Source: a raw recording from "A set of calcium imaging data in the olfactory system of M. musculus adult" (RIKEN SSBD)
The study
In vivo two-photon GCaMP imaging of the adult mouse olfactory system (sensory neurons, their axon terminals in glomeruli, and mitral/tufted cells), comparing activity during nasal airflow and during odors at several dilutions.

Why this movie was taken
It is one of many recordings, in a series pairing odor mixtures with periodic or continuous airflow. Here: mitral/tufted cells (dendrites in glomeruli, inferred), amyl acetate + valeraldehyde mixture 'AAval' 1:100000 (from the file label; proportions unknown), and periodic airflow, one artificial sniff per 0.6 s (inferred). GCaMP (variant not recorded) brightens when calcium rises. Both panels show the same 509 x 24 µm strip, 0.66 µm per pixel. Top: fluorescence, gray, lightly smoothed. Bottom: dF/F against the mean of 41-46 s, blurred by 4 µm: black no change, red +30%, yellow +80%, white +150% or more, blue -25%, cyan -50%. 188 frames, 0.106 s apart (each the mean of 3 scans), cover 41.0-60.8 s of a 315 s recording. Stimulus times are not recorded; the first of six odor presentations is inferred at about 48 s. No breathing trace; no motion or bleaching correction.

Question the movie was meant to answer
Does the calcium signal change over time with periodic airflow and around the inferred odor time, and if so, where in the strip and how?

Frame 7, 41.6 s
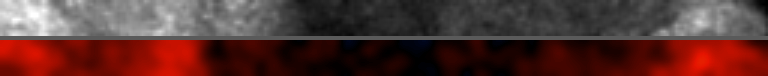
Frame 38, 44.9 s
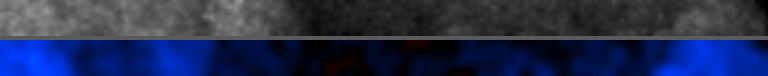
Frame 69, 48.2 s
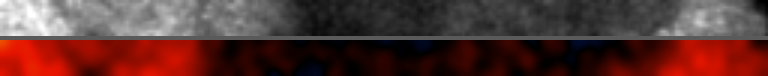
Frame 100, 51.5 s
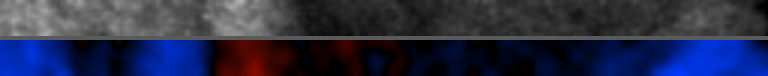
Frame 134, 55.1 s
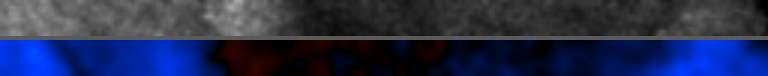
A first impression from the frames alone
The odor suppresses two glomeruli in two ways: one keeps a reduced beat above its usual floor, the other is pushed below its usual trough and then rebounds. Seen: in the kymograph the outer glomerulus still makes two small humps up to its mean near 48.8 and 49.4 s, at the expected sniff times, with troughs about as deep as earlier ones. Its sniff response is reduced, not abolished. The third glomerulus stays 9-23% below its mean for the same two sniffs, lower than its usual trough of about 10-15%, then crests at about 26% at 50.1 and 50.7 s, about twice normal. Inference: losing phasic sensory input would remove crests but leave the floor, as in the outer glomerulus. Going below the floor suggests that tonic calcium is also removed, by local inhibition of the tufts or by silencing tonic receptor activity. The rebound fits release from such suppression. Two mechanisms may therefore act within one 509 µm strip.

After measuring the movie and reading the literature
Odor silences a sniff-driven glomerulus, which then overshoots
In two recordings with rhythmic airflow, a brief odor almost erased two regular sniff responses in one spot of the mouse olfactory bulb, its calcium drifted below its usual low point, and the next sniff responses peaked higher than normal; a second spot was only weakened but also dipped below its usual low point.

First, what is untested: nothing in this dataset separates loss of receptor input from inhibition within the bulb, and only one odor event per file is available.

Under periodic airflow several glomeruli beat once per 0.6 s. During the odor some brighten while two lose signal. The first reader proposed that the outer one merely loses part of its sniff response, whereas the third is actively pushed below its floor and then rebounds.

Part of this is seen, in 2 of 2 periodic movies. In the third glomerulus two sniff responses nearly vanish (rises 6-10% against 43%). Troughs reach -42% and -34%, against about -20%, and the next crests are 39 and 45% (main) and 51, 45 and 48% (VALaa), above every control crest. The effect fills one glomerulus, without lateral movement by a test that detects an imposed shift. The inner neighbour keeps about its full beat, apart from one weaker sniff in VALaa.

The claimed contrast fails: the outer glomerulus also undershoots in 2 of 2, to -49% against -39±3% and to -48% against -38±3%. The difference is of degree.

The idea that losing phasic input must leave the floor intact is also weak. A trough in a regular beat need not be a resting level. In 2 of 2 movies the first missed sniff leaves the third at its usual trough; only later does it drift lower. In main one exponential describes this (tau 0.35 s, asymptote -36%). Against this account, the VALaa fit is poorer, its ordinary fall flattens near -20%, and its last odor values lie below the fitted asymptote; ordinary decay does not fix the floor. Under continuous airflow 0 of 2 movies show a fall, although haze from neighbours could hide a small one. Tonic suppression is thus unneeded, not excluded.

The high crests afterwards are real in 2 of 2 but narrower than 'twice normal': the first rise is doubled because it starts low, while later rises are only 48-59% and stand partly on a raised floor. Recovery from depression or release from inhibition could explain them. The right glomerulus lost most of a beat after excitation in main and did not overshoot, so no general rule follows.

The nearest opened paper, PMC8059884, reports mitral/tufted suppression nearly always with reduced glutamate, favouring lost input; PMC7335155 reports inhibitory responses in receptor neurons. What may be new is only the sniff-by-sniff sequence in one glomerulus. The likely source, Iwata et al. 2017, could not be opened. The two-mechanism reading is not supported.

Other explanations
1. Two mechanisms, tonic inhibition only in the third (reader's reading). For: near-complete loss, troughs at z -6 and -7, high crests only there. Against: outer also undershoots in 2 of 2; gradual crossing; 0 of 2 continuous movies show a fall, though haze could mask a small one. About 15%.

2. Inhibition within the bulb as at least a contributor to the lost sniff response. For: the third lies between strongly activated neighbours. Against: the inner early glomerulus beside it keeps about its full beat (rises 67, 73 vs 72±8 in main; 69, 46 vs 64±8 in VALaa, so one weak); PMC8059884 reports suppression nearly always with reduced glutamate. About 30%. Untested.

3. Receptor-level inhibition or reduced sensory release. For: PMC8059884 and PMC7335155 make it plausible and glomerulus specific. Against: no receptor imaging. About 50%. Untested.

4. Movement, focus or haze. No lateral shift; borders match glomeruli; haze raises, not lowers. Depth not directly tested. Under 5%.

5. High crests as leftover neighbour signal. By the second crest the big neighbour is at or below baseline and the dim border adds little. Under 10%.

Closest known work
Nearest, PMC8059884 (opened passages): mouse glutamate and mitral/tufted calcium imaging. Same: odor suppression in some glomeruli, nearly always with lower glutamate, including below baseline; pure glutamate suppression in 7.2% of glomerulus-odor pairs. Differs: no artificial-airflow beat with missed-sniff floor and later high crests in the passages read. Left as possibly new: only that sniff-by-sniff sequence, in one glomerulus.

PMC7335155 (opened passages): mixture antagonism and inhibitory responses in receptor neurons. Differs: input, not output; no airflow beat.

PMC7378796 (opened passages): sniff-locked calcium in sensory input and mitral/tufted cells; GCaMP6f decay about 150 ms cited. Differs: no missed-beat floor or overshoot in the passages.

PMC13116878 (opened passages): airflow-dependent basal glomerular activity allowing graded decreases. Differs: slow basal ratios.

PMC3610170 (opened passages): mitral/tufted glomerular sniff dynamics; no match in the passages.

PMC3578271 (abstract only): offset responses in juxtaglomerular neurons.

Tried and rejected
Movement test with imposed-shift control: no lateral shift. Texture gain: supports loss in the third, too noisy for single troughs. Haze correction: slopes disagree between the two continuous movies, so only indicative; it changes the third by a few percent. Absolute gray level across periodic and continuous files: plane and brightness differ (x-offset 2-3 px, profile correlation 0.71-0.93), not used. Decay from ordinary sniffs alone: asymptote undetermined. 'Twice normal' as beat amplitude: true only of the first rise (81 vs 43, 86 vs 43); later rises are 48-59. Not runnable: other five presentations, depth tracking, receptor or glutamate imaging, GABA block.

Could processing make it? The excerpt holds one odor event per file, so chance state changes are judged on two events. Three-scan averaging samples each sniff about 5.7 times and can clip crests and troughs, but controls share this and the changes exceed their range. The strip has no depth information; the unknown detector offset scales percentages, not the ordering. The 4 µm blur of the lower panel was not used.

